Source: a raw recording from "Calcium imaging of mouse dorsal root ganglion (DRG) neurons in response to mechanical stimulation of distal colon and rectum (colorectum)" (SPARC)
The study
The authors image whole DRGs ex vivo, still connected to the colorectum, to ask which sensory neurons respond to mechanical (distension, mucosal shear) and chemical stimulation of the colorectum, and where those neurons lie.

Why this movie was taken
It is one of many routine recordings across ganglia, mice and stimuli, not chosen for what it shows, and may be uneventful. L6 DRG, male mouse, 17.2 weeks, saline group. The stimulus, read from the file name, is fluid flow along the colorectal lining (mucosal shear; 20-30 ml/min in the record); onset times are not recorded. VGLUT2 sensory neurons express GCaMP6f (brighter when calcium rises); only a small share of a ganglion's neurons serve the colon. Widefield. Top: fluorescence as deposited, reduced in size. Bottom: same field, aligned, each spot's rise over its baseline relative to its surroundings (black none, white 4%), lightly smoothed; it hides field-wide changes, and focus shifts, movement or debris can light it up; rings or crescents are probably dust. 175 frames, about 0-35 s (timed from this mouse's other recordings), one kept in 12, so brief events can be missed. Scale unknown.

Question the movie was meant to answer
Do any neurons in this ganglion change calcium during the recording, and if so which, when and for how long?

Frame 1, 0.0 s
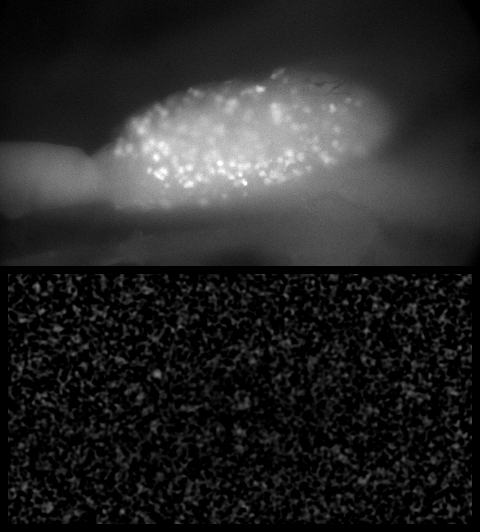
This is a whole L6 dorsal root ganglion, an oval packed with the cell bodies of sensory neurons and continuous with a nerve trunk at its narrowed end. Each neuron sends one branch to peripheral tissue and another to the spinal cord. Known physiology predicts that when flow shears the colorectal lining, mechanically gated channels in responsive endings will depolarise them, and spikes will travel up the axon and into the soma. There, voltage-gated channels admit calcium, which GCaMP6f reports as a fast rise and a decay over a second or more. Only a few of these cells should supply the colon, since most L6 afferents serve other targets, so even a strong stimulus may light very few.

At present the ganglion looks close to rest. Dozens of somata are bright, densest along one long margin and near the nerve end, but steady brightness mixes reporter expression, resting calcium and depth, so it does not mark firing. The hazy centre probably comes from deeper, out-of-focus neurons. The rise-over-baseline map is mostly noise; one faint spot near the ganglion's edge, toward the nerve trunk, could be a slightly elevated neuron, but a single frame cannot show that it is a calcium event.

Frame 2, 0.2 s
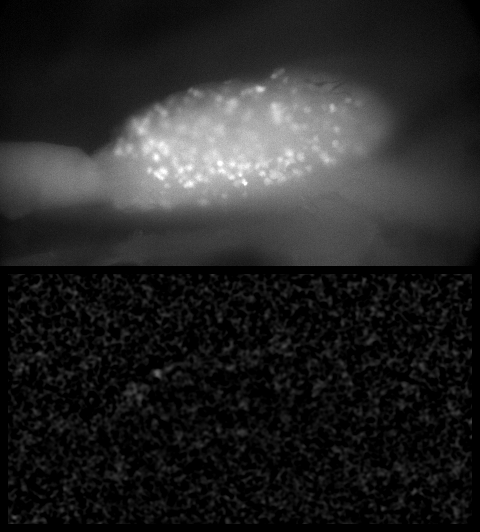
The ganglion remains close to rest, with one candidate neuron whose calcium may already have been raised when recording began. The faint spot near the margin toward the nerve trunk is still there 0.2 s later, at the same place and about the same strength, so it is less likely to be random noise. It overlies one of the somata along that margin. A neuron that fired shortly before the recording could look like this, because somatic calcium is cleared by pumps and buffers over a second or more, but no onset is visible and the rise is small.

A weaker, diffuse patch now covers the neighbouring cluster of bright somata, and a thin streak follows the ganglion's edge from the spot. Spikes in single neurons should light discrete round somata, so a slight shift or focus change probably explains the streak and perhaps the patch. No other neuron shows a convincing rise, so nothing yet indicates a response to shear.

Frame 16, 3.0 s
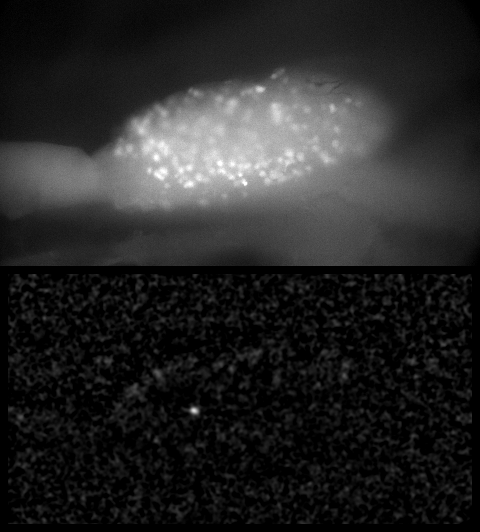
One neuron inside the ganglion, toward the nerve-trunk end, has switched from rest to raised calcium, the first convincing event of the recording. Its compact, soma-sized signal was at most a noise-level trace at 2.0 s, strong by 2.6 s and still up at 3.0 s, while neighbours stayed flat. A fast rise in one cell that then holds is what spikes opening somatic calcium channels should produce; movement would shift adjacent somata too, and the ganglion is steady here. The hold could mean continued firing or just slow calcium clearance and GCaMP6f decay. The cell does not stand out in the raw image, and haze from surrounding neurons probably dilutes its rise of about 4%.

Mucosal shear could have driven it, but without an onset time, spontaneous firing or another input remains possible.

The marginal spot halves by about 1.4 s, then strengthens again by 2.8 s, so a single recovery from earlier spikes no longer fits. The ganglion hardly moves meanwhile, so movement does not explain the flicker either, and its cause stays open.

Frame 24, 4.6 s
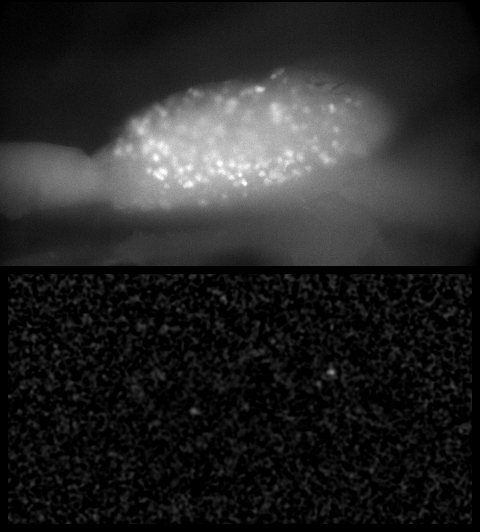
The first responding neuron is recovering. Its calcium stays high until about 3.2 s, then falls steadily to a faint remnant at 4.6 s, giving an event of roughly 2 s with a rise faster than its decay. That favours a brief burst of spikes over continued firing: once the calcium channels close, pumps and intracellular stores probably clear the soma, with GCaMP6f unbinding adding some lag. In comparable ganglia the somatic signal usually returns to baseline within 1–2 s of a spike (PMC6513768). If shear drove it, the response was transient, although flow may have continued.

A second candidate appears in the half of the ganglion away from the nerve trunk. A small spot over a bright soma emerges by 3.6 s and persists, modest, through 4.6 s. The ganglion is steady while this spot rises and shifts only at 4.6 s, by a small fraction of a soma's width, so movement is a poor explanation and a calcium response is probable. The marginal streak fades with that shift, so the streak probably reflects position rather than firing. A mid-ganglion spot is faintly raised near 3.6 s, too weak to call; the other neurons stay near baseline.

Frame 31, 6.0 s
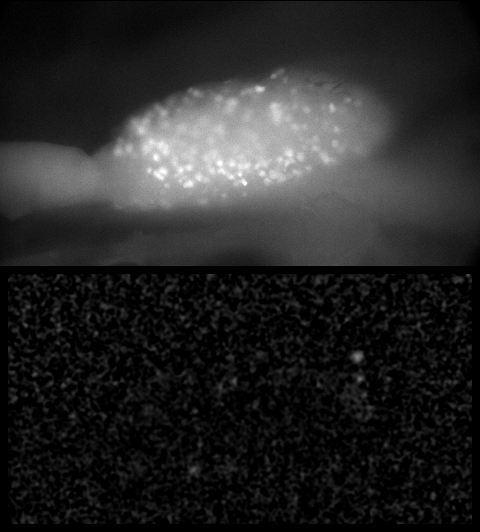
The first responding neuron has essentially returned to rest, its remnant sinking into noise by about 6 s. The second candidate holds until about 5.3 s, then fades by 6.0 s along with a tiny companion beside it. Its rise began before the ganglion shifted at 4.6 s and lasted about 2 s, much like the first responder's, so a short burst of spikes remains the better reading.

Just after that shift, calcium probably rises in several cells of the far half. A spot nearer the far pole appears from 4.8 s, a larger one by the dark surface marks grows from about 4.8 s through 6.0 s, and diffuse patches appear beside them and at the long margin. The ganglion moved nearly as one piece and stays displaced by far less than a soma's width, so local tilt is not evident; a shift that small should alter brightness there by well under 1%, against the 2–4% seen. The broader spots match no bright soma and could be deeper, blurred neurons.

Flow starting to tug on the tissue could both move the ganglion and recruit these cells, but that is a guess, since onset is not recorded and a subtle focus change remains possible.

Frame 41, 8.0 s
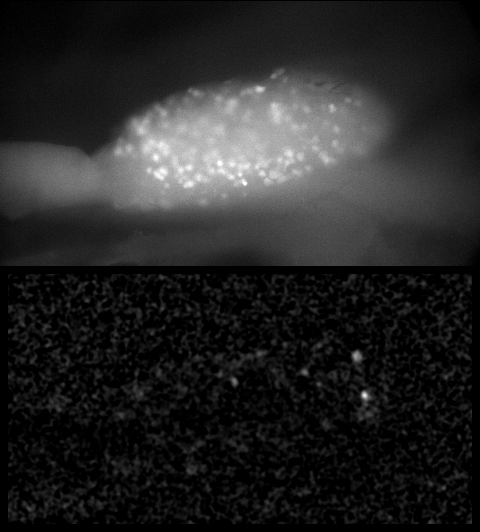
A second neuron now gives a convincing calcium rise, in the far half of the ganglion away from the nerve trunk. Its compact signal is barely above noise at 6.4 s, clear by 6.6 s, strong from 7.0 to 7.6 s and slightly weaker at 8.0 s, about 6% above its surroundings. A rise within about half a second and then a hold fits a burst of spikes opening somatic calcium channels, with slow clearance or continued firing keeping calcium up. No bright soma marks the place, so it may be a dim or deeper cell.

The larger spot nearer the surface marks has stayed roughly level since about 6 s without decaying. Sustained firing in a deeper cell could do this, and a lasting focus shift is less likely, because the ganglion keeps its position and sharpness. The small spot between them fades after about 7.0 s, so the three do not follow one time course.

Two spots toward the ganglion's middle brighten together for about half a second near 6.4 s and fall back while the tissue is steady, so brief spiking there is more likely than movement. The stimulus link remains unproven.

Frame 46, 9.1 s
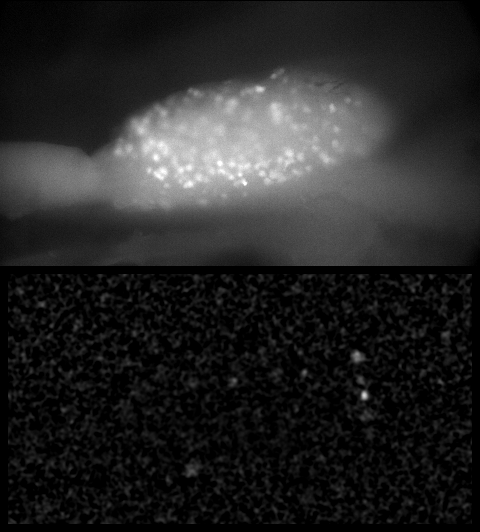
The second responding neuron is still holding its calcium up, about 2.5 s after its rise at 6.6 s. The first neuron had almost recovered within about 2 s, so passive clearance alone now seems a poor explanation. Repeated spiking probably keeps calcium entering this soma, although slower calcium handling in this cell could also prolong it.

The neighbouring spot by the surface marks also stays nearly level. For about a second around 8.0–8.6 s the whole field dims by about 4% in the ganglion, and in trunk and empty background too, which leaves a broad, weak pattern in the map. A change so uniform lies in the light reaching the camera, not in the neurons. The two compact signals barely change with it, which favours calcium in both. The small spot between them weakens through it and returns, faintly, from about 8.6 s.

The mid-ganglion spot rises at 8.0 s and declines by 9.1 s, close to this dimming, so a second brief calcium rise there is possible but cannot be separated from it. A faint patch at the long margin toward the trunk outlasts the dimming but is too diffuse to call firing.

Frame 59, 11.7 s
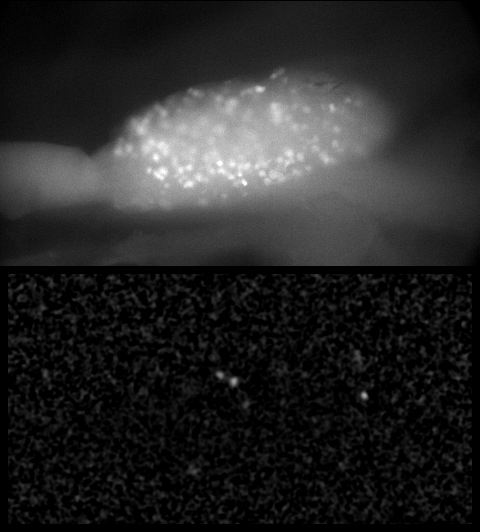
Two neighbouring neurons near the middle of the ganglion now raise their calcium, while activity in the far half winds down. The cell nearer the trunk is faint at 10.5 s and clear by 10.9 s, then dims slightly by 11.7 s as its neighbour strengthens. Their offset timing and the flat surroundings favour separate spike bursts over a common shift, and the ganglion holds its position and focus meanwhile. The neighbour is the cell that brightened briefly near 6.4 s and perhaps 8.2 s, so this looks like its strongest of several short bursts. A third spot beside them stays too faint to call.

The second responder weakens after 9.9 s but remains elevated about 5 s after onset, so its firing has probably slowed. The spot by the surface marks, level until about 9.5 s, declines gradually to about half by 11.7 s. That plateau and partial decay make calcium more likely there, though a slow refocus is not fully excluded.

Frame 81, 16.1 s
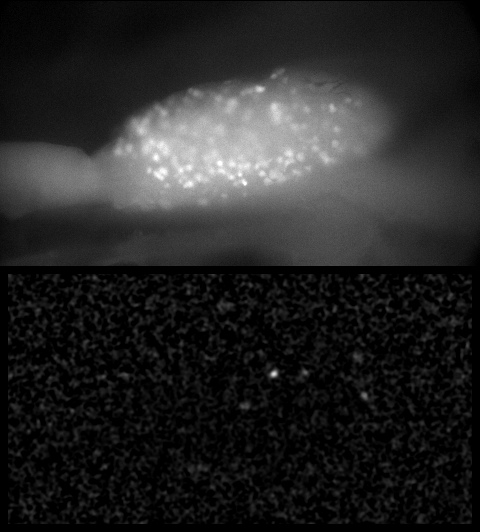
A neuron in the half of the ganglion away from the trunk is starting a new burst. Its signal is near noise until 14.9 s, faint at 15.3 s and the strongest in the map by 16.1 s. A steep rise confined to one soma suits spike-driven calcium entry. It overlies a bright soma, where a small shift could add a little, but the ganglion is steady over this rise. A weaker spot over a nearby soma is raised with it, on an irregular time course of its own; a decay would help settle both.

The two mid-ganglion neurons fall to less than half by 13.1 s and near baseline by about 14.5 s, giving rises of roughly 2 s at half height, like the first responder. Their third neighbour stays faintly raised throughout, without a clear onset.

The second responder is still elevated over 9 s after onset, dimming near 12.1 and 13.9 s and recovering by 14.7 s. Renewed firing could explain this, so my earlier suggestion that its firing was winding down looks premature. The spot by the surface marks also partly returns and fluctuates around half its earlier height, so it has not simply decayed.

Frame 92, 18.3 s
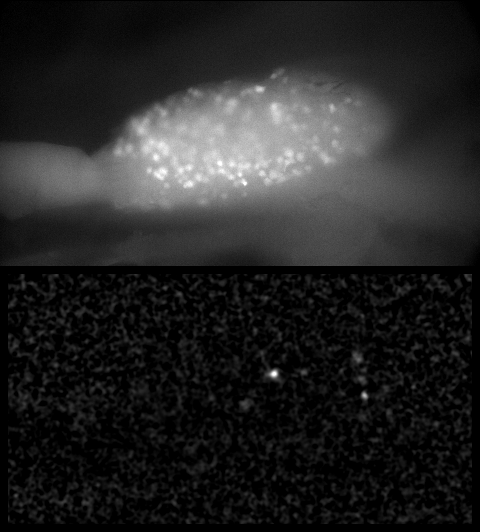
The neuron over the bright soma in the far half is probably firing a second run of spikes on top of the first. Its calcium peaks near 16.4 s, sags slightly through 16.7–17.9 s, then climbs to its highest level yet by 18.3 s. The first responder was recovering after a comparable time, so renewed spiking best explains the second step. The nearby companion peaks near 16.7 s and weakens while this neuron climbs, so a shared shift explains the pair less well; no decay has yet settled it.

The second responder, now almost 12 s past onset, weakens near 16.5 s, recovers by 16.9 s and remains raised. That could reflect irregular firing, though frame noise may exaggerate the dips. The patch by the surface marks and the small spot beneath it strengthen again from about 17.9 s. The ganglion does not tilt or shift at this time, so calcium returning in both is the likelier reading, though both are weak.

A diffuse patch at the long margin, faintly raised for some 12 s, brightens near 16.9 s and then fades. It is too broad for one sharp soma; a deeper neuron or a focus effect could produce it.

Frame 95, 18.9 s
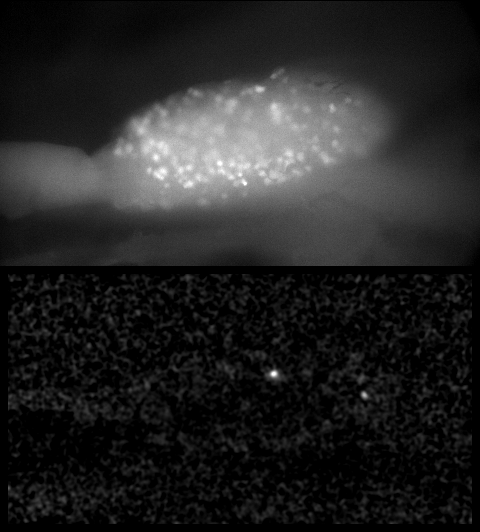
Two neurons in the half of the ganglion away from the trunk are keeping their calcium up, while the weaker signals around them sink back. The neuron over the bright soma is near its peak about 3.5 s after its rise began, longer than the first responder's whole event, so continued spiking probably still feeds calcium into it. The second responder, now about 12 s past onset, holds at a lower level with no clear decay.

A broad, weak pattern over the nerve trunk and ganglion builds from 18.5 s as the whole field dims by about 4% in the ganglion, background included, just as it did near 8 s. That is a change in the light reaching the camera, not in the neurons. The patch by the surface marks weakens by 18.9 s, and the small spot beneath it begins to follow; both are too close to the dimming to time a recovery. The two compact signals ride through it, making calcium more likely in both. A faint mid-ganglion spot also fades, too weak to call.

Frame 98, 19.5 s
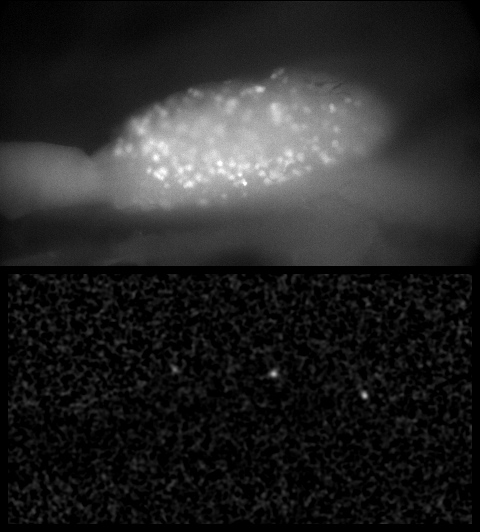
The neuron over the bright soma in the far half is beginning to recover, about 4 s after its rise began. Its calcium signal is still strong at 18.9–19.1 s, then slips through 19.3 s to a clearly lower level at 19.5 s. Slower firing would let pumps and buffers outpace calcium entry. The field-wide dimming ends over the same interval, but the fall starts before it ends, so the light change alone does not account for it; a continued smooth decline would favour calcium. The second responder stays raised, if anything slightly stronger at 19.5 s, so the two cells are not changing in step. That argues against one shared cause and suits independent firing.

A compact spot appears in the trunk-side half at 19.5 s, weak at 19.3 s, while its surroundings stay flat. It lies several soma widths from the first responder, nearer the margin, so it would be a different neuron. One frame cannot establish an event.

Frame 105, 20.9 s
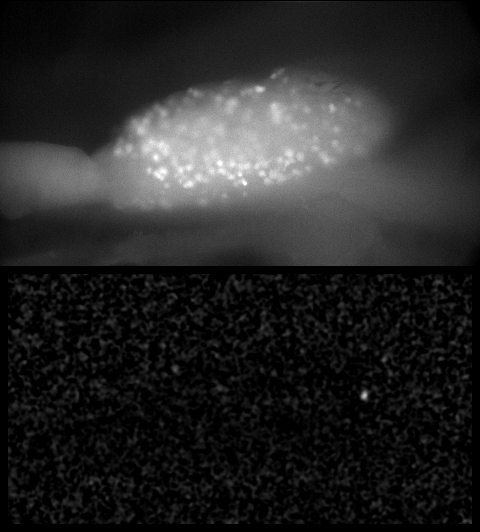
The neuron over the bright soma has returned to rest, completing a rise of about 5 s. Its signal falls steadily from 19.1 s, is faint at 20.1 s and is lost in noise by 20.5 s. This is the smooth decay I was waiting for, and it continues after the field-wide dimming has ended, so calcium is now the better explanation. Firing probably stopped or slowed near 19 s, letting pumps and buffers clear the soma.

The second responder stays strongly raised over the same interval, about 14 s after onset. Such divergence argues against a shared shift and suits one cell that keeps firing beside others that fire in bursts, although slow calcium handling or a lasting local focus change could also prolong it.

The trunk-side spot holds from 19.5 to about 20.3 s, then weakens to roughly two thirds of its height by 20.9 s without disappearing. With more than a second of compact signal and steady tissue, a small calcium rise in one neuron there is probable.

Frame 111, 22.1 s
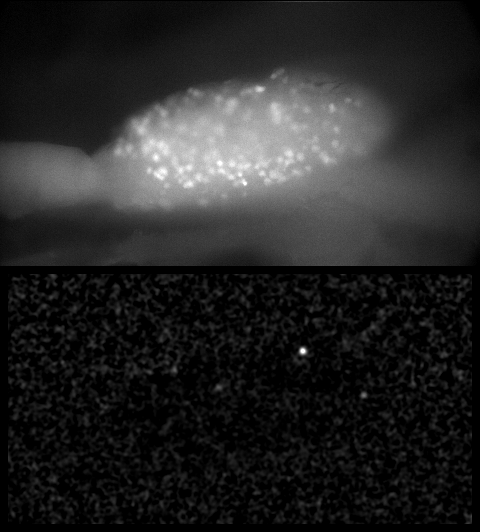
Another neuron in the half of the ganglion away from the trunk, near the margin beside the surface marks, is now strongly active as the second responder begins to recover. The new cell's calcium signal is faint at 21.1 s, climbs through 21.7 s and is the brightest in the map by 21.9–22.1 s. A climb over roughly a second, to about 10% above its surroundings, suggests that a train of spikes is adding calcium faster than the soma can clear it. The signal is compact with flat surroundings, and no bright soma is obvious there, so movement is a poor explanation. A weak spot beside it fades as it strengthens, so the two do not rise together.

The second responder falls steadily from about 21.3 s to a faint remnant at 22.1 s, some 15 s after onset. This decline suits calcium clearance after firing slows, though it has dipped and recovered before.

The trunk-side neuron brightens once more near 21.7 s before fading, and a mid-ganglion spot begins to rise from about 21.7 s. Both are small. Cells rising as others fall suggests separate firing, but does not link any of it to shear.

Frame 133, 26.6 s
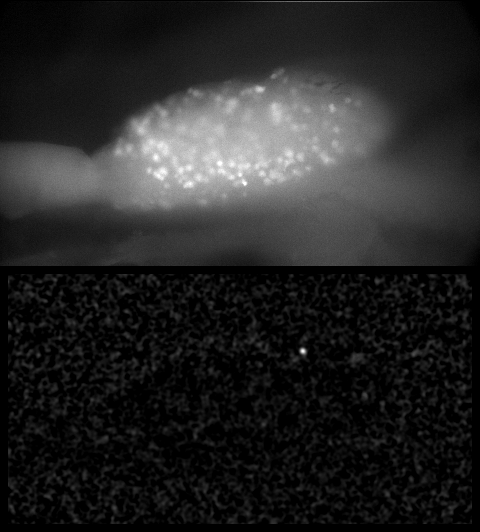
The neuron beside the surface marks is keeping its calcium high, now for about 5 s since it began to climb near 21.1 s. Its signal stays strong and fixed in one soma-sized place, near its peak until about 25 s and roughly a quarter lower at 26.6 s. The first responder had largely recovered within about 2 s, so repeated spiking probably keeps calcium entering here, although slow clearance could also hold it up. The surface marks keep the same contrast, so a focus change is an unlikely cause.

The second responder had not finished at 22.1 s, so my reading of that decline as its recovery was premature. Its calcium bottoms near 22.5 s, rises again by 23.3 s, holds unevenly through 25.1 s, then sinks to near noise by 26.6 s. Another short run of spikes would explain this while its active neighbour barely changes, suggesting irregular, independent firing.

A mid-ganglion cell completes a small, compact rise, highest near 22.7 s and gone by about 25 s, which a few spikes could explain. A faint patch nearer the far pole at 26.6 s is too diffuse to call firing. The rest of the ganglion stays near baseline, and no link to shear is established.

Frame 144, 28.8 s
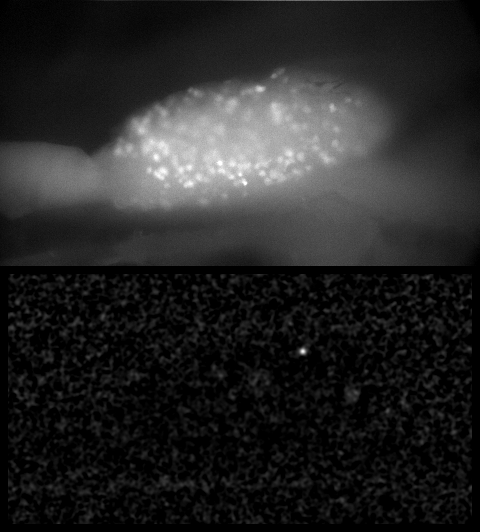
The neuron beside the surface marks still holds its calcium high, almost 8 s after it began to climb. Its soma-sized signal stays fixed and nearly level from 26.6 to 28.8 s, so steady firing, with calcium entry balancing clearance, probably sustains it. Between 26.6 and 28 s the whole ganglion slides back most of the way from the small displacement it took at 4.6 s, and this signal does not change with it, which makes movement an unlikely cause; only a decay would settle it. Flow stopping could release the tissue in this way, but that is a guess.

At the second responder's position, a weaker signal returns by 27.0 s, peaks near 27.4 s and is almost gone by 28.2 s. A rise and fall of about 1 s suits a few spikes, and fits the irregular firing I inferred for that cell while its active neighbour stayed level.

From about 28.2 s, just after the ganglion shifts, two diffuse patches appear, one mid-ganglion and one slightly trunkward of that cell. They are too broad and weak to call firing; the changed position or focus, or deeper, blurred neurons, could produce them.

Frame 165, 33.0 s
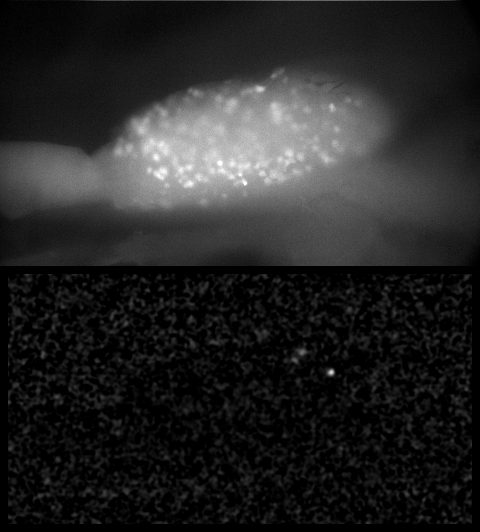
The neuron beside the surface marks is finally recovering, while another in the same half of the ganglion becomes active. The first cell's calcium stays high through about 29.6 s, then declines in steps to roughly half its peak by 31.6 s and less by 33.0 s. That gradual decay, after some 8 s of elevation, is what clearance should produce once firing slows, and supports calcium over a lasting focus change. The steps suggest firing that thins out before it stops, and a small spot beside the cell, possibly a neighbouring neuron, adds some signal.

The new signal is near noise at 31.0 s, clear by 31.6–31.8 s, strong by 32.2 s and still up at 33.0 s. It overlies the same bright soma as the second candidate of 3.6–5.8 s, so this neuron is probably firing a second, stronger burst. The ganglion and the marks hold steady as it rises, and other bright somata nearby stay flat, favouring calcium over refocusing.

The diffuse patches fade without becoming compact, so they still do not count as firing.

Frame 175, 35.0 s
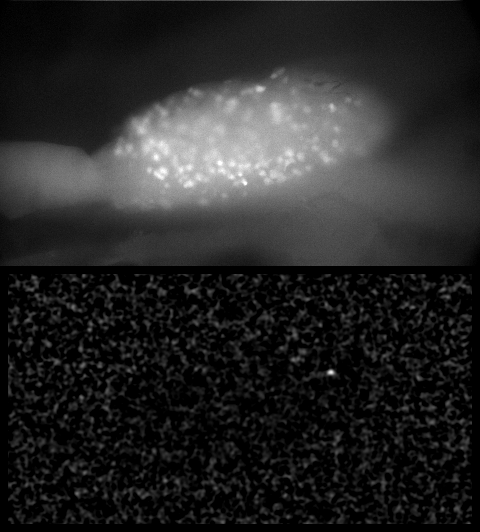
The neuron over the bright soma in the far half keeps its calcium raised to the end of the recording, more than 3 s after its onset near 31.6 s. It climbs again from 33.0 s to a peak near 33.6 s, about 7% above its surroundings, and stays near that level through 34.8 s, so repeated spiking probably still feeds calcium in. It looks smaller at 35.0 s, but noise also rises across the field then, so recovery cannot be claimed. Its earlier rise of about 2 s at the same soma had a clear decay, which makes calcium the better reading here too.

Beside the surface marks, the recovering cell sinks to its lowest near 33.6 s, then a compact spot regrows from 34.0 to 34.6 s and weakens by 35.0 s. A short run of spikes, in that neuron or its close neighbour, would fit. A faint trunk-side patch at 34.0 s is brief and diffuse, too weak to call.

Overall, a handful of neurons, mostly in the far half, probably raised calcium for about 2 s to about 20 s, with staggered onsets. Some began just after the ganglion's small shift at 4.6 s, but the first responder preceded it and this last burst followed its return, so spontaneous firing remains possible for at least some cells.

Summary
Sensory neurons in this L6 ganglion stayed mostly near rest while a few raised calcium separately. Spikes normally open somatic calcium channels; GCaMP6f reports the entry, and clearance restores rest. A trunk-side neuron rose at about 2.2–2.6 s and largely recovered by 4.6 s. A neuron over a bright soma toward the far pole rose by 3.6 s for about 2 s, then fired a stronger burst from 31.6 s to the end. The second responder, near the far pole, rose near 6.6 s and stayed elevated, with dips, until about 22 s, then returned in shorter runs until about 28 s. Two mid-ganglion neurons had rises at 10.5–14 s, one of them after briefer ones. A neuron over another bright soma was raised from 15.3 to 20.5 s in two steps, and one beside the surface marks from about 21 to 33 s. Weaker, probable rises came from a trunk-side cell (19.5–22 s), a mid-ganglion cell (21.7–24.5 s) and two spots near the far pole from 4.8 s, one broad enough to be a deeper neuron. The whole ganglion shifted by far less than a soma's width at 4.6 s and mostly returned at 26.6–28 s; that shift is too small to make the compact signals. Two broad patterns, near 8.3 and 18.9 s, were brief dimmings of the whole field.

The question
Yes, for a few neurons, at separate positions and times. The clearest are the trunk-side cell (3.0 s frame, about 2 s), the second responder (8.0 to 27.4 s, about 20 s with deep dips), the bright-soma cell (18.3 s, about 5 s), the cell beside the marks (22.1 s, about 12 s including decay) and the final cell (4.6 s frame, about 2 s; then over 3 s and unfinished at 35.0 s). The mid-ganglion pair is probable. The movie does not show whether shear caused any of this, because flow onset is not recorded and no colonic label identifies the cells. The small displacement from 4.6 to about 27 s may mark the flow: another shear recording of this ganglion shifts at nearly the same times. If so, the second responder and its far-pole neighbours began soon after flow did, while the trunk-side burst came before it and the final burst after it, so those two would need another cause.

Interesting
1. Event durations ranged from about 2 s to about 20 s. In this type of preparation the somatic signal usually returns to baseline within 1–2 s of a spike (PMC6513768), so the long rises probably reflect continued spiking, as in slowly adapting afferents, though slower clearance in some cells is possible. I am fairly sure of the difference, less of its cause. Repeating timed shear while recording spikes, and comparing decay after a set number of evoked spikes, would separate these.

2. The second responder dipped and recovered repeatedly while neighbours did not follow. This suggests irregular firing; confidence is moderate because some dips approach noise. In a distension recording of the same field, this position and the two far-pole spots also brighten together just as the tissue shifts, as an afferent sensitive to both stretch and shear would; a shared mechanical or focus effect could mimic that. Recordings without flow, then with the nerve cut or conduction blocked, would test whether activity starts in the periphery or the ganglion.

3. Most clear responders lay in the half away from the trunk, and some matched no bright soma, so resting brightness may predict activity poorly. Earlier mapping found shear-sensitive classes spread through L6, with only high-threshold distension afferents clustered, caudally (PMC6513768), so this grouping may be chance. Confidence is low: there are few cells, and depth and focus bias detection. Retrograde tracing from the colon with volumetric imaging would test it.

